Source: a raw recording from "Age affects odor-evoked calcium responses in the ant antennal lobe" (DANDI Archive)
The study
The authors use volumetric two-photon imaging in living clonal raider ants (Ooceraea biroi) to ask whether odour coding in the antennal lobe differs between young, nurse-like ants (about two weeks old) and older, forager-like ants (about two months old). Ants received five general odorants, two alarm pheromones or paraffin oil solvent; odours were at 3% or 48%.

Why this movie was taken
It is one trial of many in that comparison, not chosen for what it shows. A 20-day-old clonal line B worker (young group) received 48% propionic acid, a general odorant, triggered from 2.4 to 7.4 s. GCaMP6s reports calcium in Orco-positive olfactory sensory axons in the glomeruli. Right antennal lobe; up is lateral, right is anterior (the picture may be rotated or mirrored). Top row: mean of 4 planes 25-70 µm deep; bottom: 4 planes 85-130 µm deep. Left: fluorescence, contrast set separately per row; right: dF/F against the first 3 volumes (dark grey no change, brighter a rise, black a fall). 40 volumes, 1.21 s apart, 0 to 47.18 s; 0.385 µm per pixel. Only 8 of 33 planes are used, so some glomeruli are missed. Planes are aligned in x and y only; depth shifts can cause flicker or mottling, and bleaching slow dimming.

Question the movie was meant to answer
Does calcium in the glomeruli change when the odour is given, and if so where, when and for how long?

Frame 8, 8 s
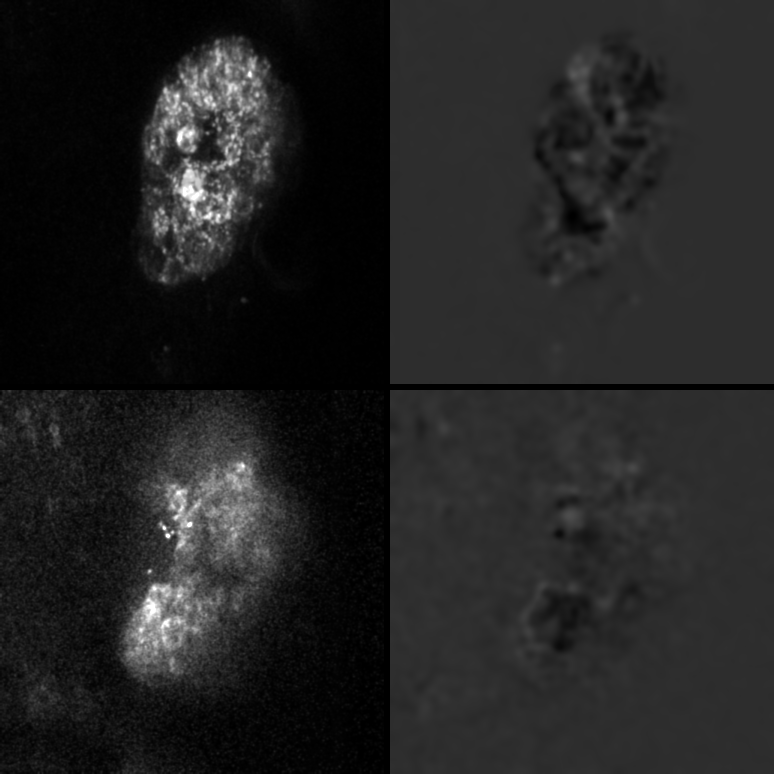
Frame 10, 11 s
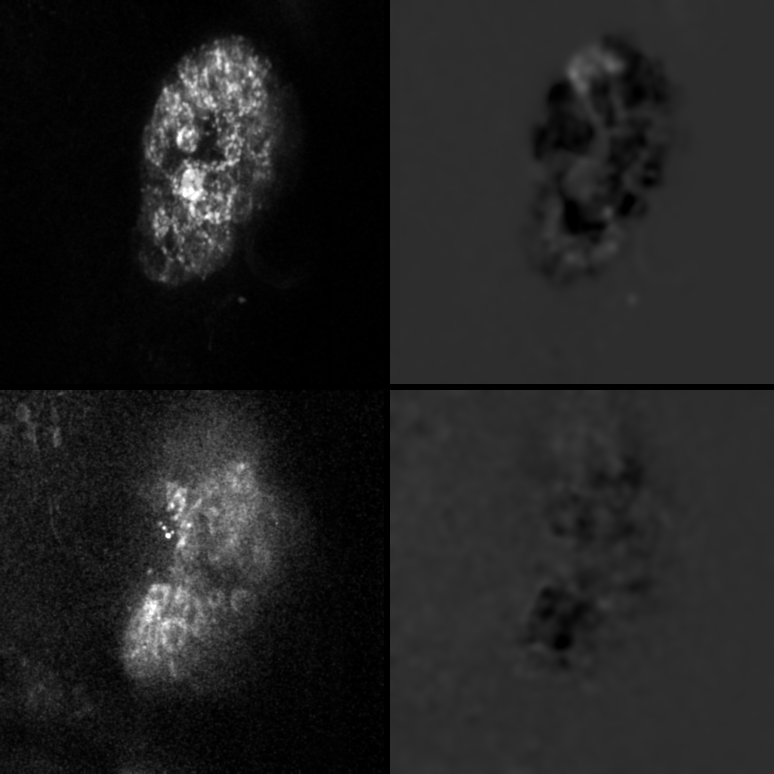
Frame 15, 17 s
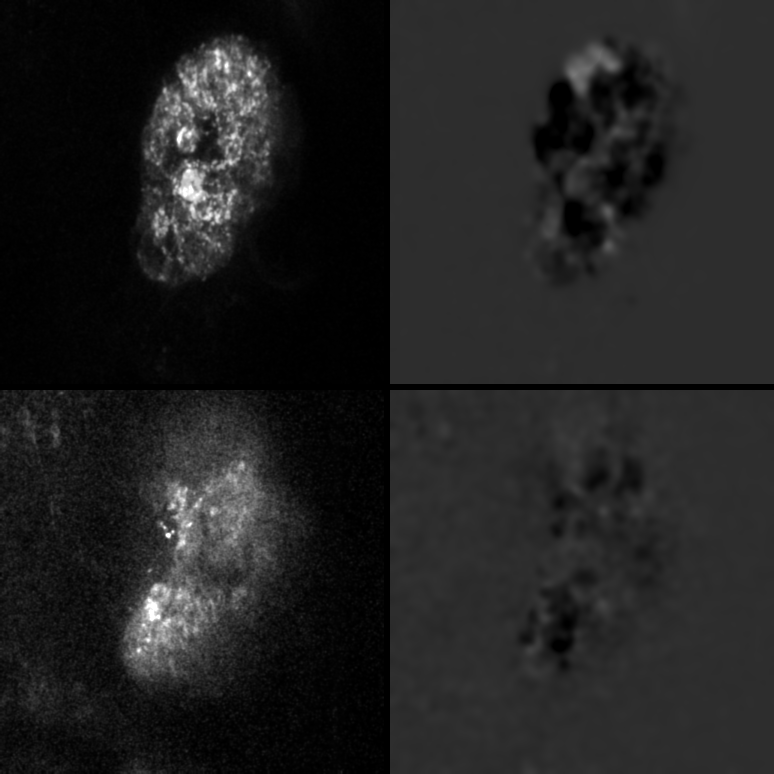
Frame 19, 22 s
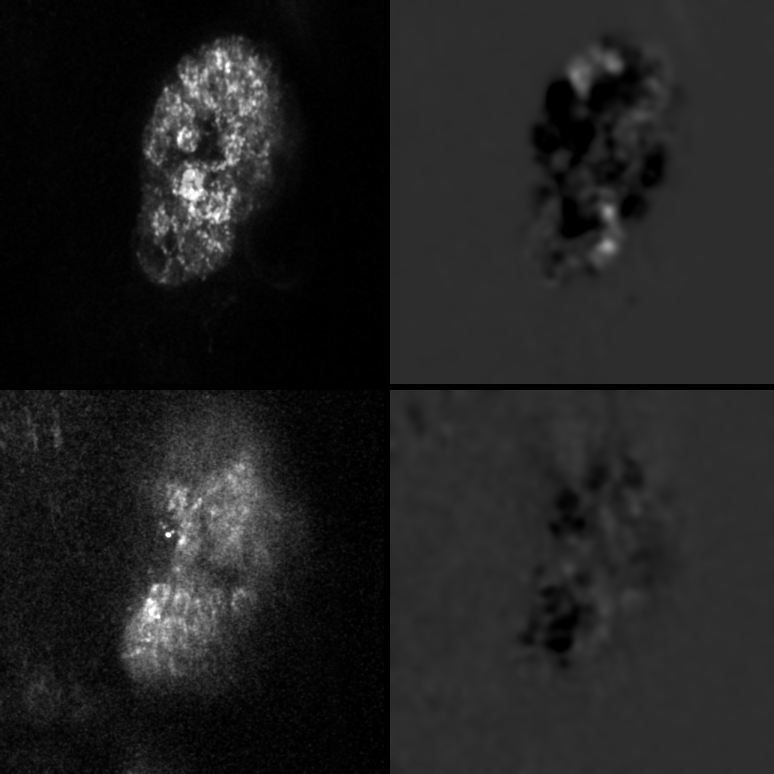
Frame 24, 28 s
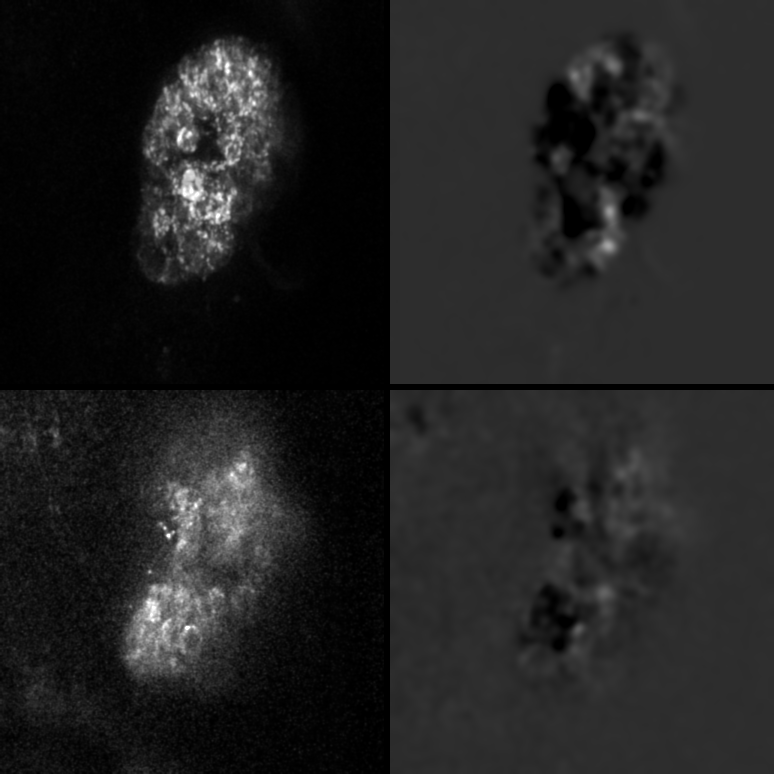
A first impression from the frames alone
Compartment-shaped fall in axon calcium signal starts during the odour and outlasts it by about 40 s. Seen: the medial patch darkens during delivery, posterior compartments follow, and both remain just over 20% below baseline at the end. Their edges are sharp and a neighbouring bright cluster is spared, which uniform bleaching would not produce. Earlier notes report preserved axon texture until 31 s and a closely matching map in a second trial. Known: odorants can suppress spontaneous receptor firing, and GABA can reduce fly axon terminals presynaptically over seconds. Inference: 40 s is long for either alone, so lingering acid, pH effects on the antenna or indicator, prolonged receptor block, or a repeatable lasting displacement are open. If neural, it would be a large suppressive component that analyses seeking only rises would miss.

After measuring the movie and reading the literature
Propionic acid slowly dims some ant smell-axon clusters
After a 5-second puff of propionic acid, the calcium signal in seven patches of one ant's smell-nerve endings fell by about 30%, with the same map in a second trial; at least four of the seven were unaffected at that time by an alarm odour, three had recovered by the end of the recording, and the patch first singled out darkened with the alarm odour too.

First, what could not be tested: no solvent trial, no structural marker and only two depth slabs were available. A fall of fluorescence is seen; that it is calcium is inferred.

Resting sensory axons carry some calcium, so an odour can lower it. Here propionic acid brightens a cluster at the lateral tip by about half, while seven compartments fall by about 30%. Regions chosen in the same ant's second trial and read in this one separate from the rest of the lobe at about 8-11 s, reach about 0.70, and return to 0.91-0.94. The two maps correlate at 0.82, also after non-rigid registration. Motion modes that explain 69-93% of fast frame-to-frame transients explain only 12% of the fall map. Falls occur in 5 of 5 propionic-acid trials from four young ants, one at 3%. Only one trial, with an alarm pheromone, serves as contrast: 4 of 7 compartments do not fall there in the same window, two fall partly, and the medial patch falls clearly.

So the first reader's lead feature fails: the medial patch is not specific to propionic acid. Its late value of 0.71 may be drift, bleaching or, since a deep glomerulus beneath it is strongly excited by the pheromone, lateral inhibition. The large posterior compartments, in contrast, recover to 0.91 and 0.99.

Several measurements go against a clean neural reading. Only 3 of 7 compartments here, and 5 of 31 over all propionic-acid trials, return to 0.9 by the end. Texture correlation declines in every movie. The pheromone trial also sinks to about 0.8. Superficial and deep maps agree poorly. Each row averages planes 15 um apart, so an axial shift could contribute. Late darkness should not be interpreted.

The slow course need not be a feature of suppression: in this ant, excitation by propionic acid is equally slow, while pheromone excitation peaks near 10 s. Lingering acid or a lingering effect on the antenna is the simplest inference, from one ant. Receptor inhibition, sensillum coupling, presynaptic inhibition and indicator acidification are untested.

The paper already reports a very small negative deflection to propionic acid in two glomeruli of young ants, and its lobe-wide analysis looked for rises. In flies the same acid gives negative glomerular calcium responses (PMC5960692). This is therefore a new case of a known kind; what remains new is the number of compartments, the size, the delay and the slowness. The deciding test is all 33 planes with 3D registration, against each ant's paraffin-oil trial.

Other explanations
1. Repeatable odour-triggered depth displacement (about 20%). For: texture loss; incomplete recovery; averaging 4 planes 15 um apart cannot exclude axial shift. Against: motion tests with positive control, texture 0.96-0.97 at trough in 3 of 7.
2. Bleaching or baseline run-down: explains the early 3-5% loss, the pheromone trial's decline to 0.83, and probably part of the medial patch. Does not explain the selective fall near 8-11 s or the 3 recoveries.
3. Indicator acidification in the axons (about 5-10%, untested). Lobe is under perfused saline while the acid reaches the antenna; one 3% ant shows as large a fall (weak: other ant, more motion).
4. Within calcium: receptor inhibition, sensillum coupling, presynaptic inhibition. Untested and not separable. Note the pheromone trial has a strong deep rise beneath the medial patch (+0.48), so lateral inhibition there is possible too.

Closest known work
Nearest: PMC5960692 (passages read): in Drosophila, propanoic and acetic acid (1:200) induced negative calcium responses in some glomeruli during the stimulus, in a passage on sensory axons and projection neurons. Same odorant and sign; differs in species and in the negative phase being described during the stimulus.
PMC11265976 (opened): very small negative deflection in two glomeruli, same dataset; differs in size and number.
PMC5676773 (passages read): odours inhibit constitutive receptor activity in fly sensory neurons and lower glomerular GCaMP.
PMC2841603 (passages read): 12% of Camponotus responses are slow calcium falls, but in projection neurons.
PMC6660600: listed, not opened. PMC10334690: tried, not in the open collection.
Left as new: number of compartments, about 30% size, delay and slowness, in an ant's sensory axons, in 4 ants.

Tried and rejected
Rejected as the whole cause: uniform bleaching, in-plane drift (R2 0.05), non-rigid in-plane deformation, fast motion modes and slow pheromone-trial drift modes. Saturation <0.06%, no repeated frames. rec_16036936 has large displacements (23 px), so its values from frame 27 on are unusable and its 0 of 6 recovery is uninformative. Medial patch as a propionic-specific response: rejected. My first draft said the signal 'mostly returns': withdrawn after counting. Selecting compartments from the same movie biases them low, hence cross-trial regions. A check failed and was replaced by a check.
Projection check: each row averages 4 planes 15 um apart and the change panels smooth and damp; averaging could turn an axial shift into such a fall, and black display (-25%) hides depth of fall, but the left-hand fluorescence, which I used, shows the same falls.

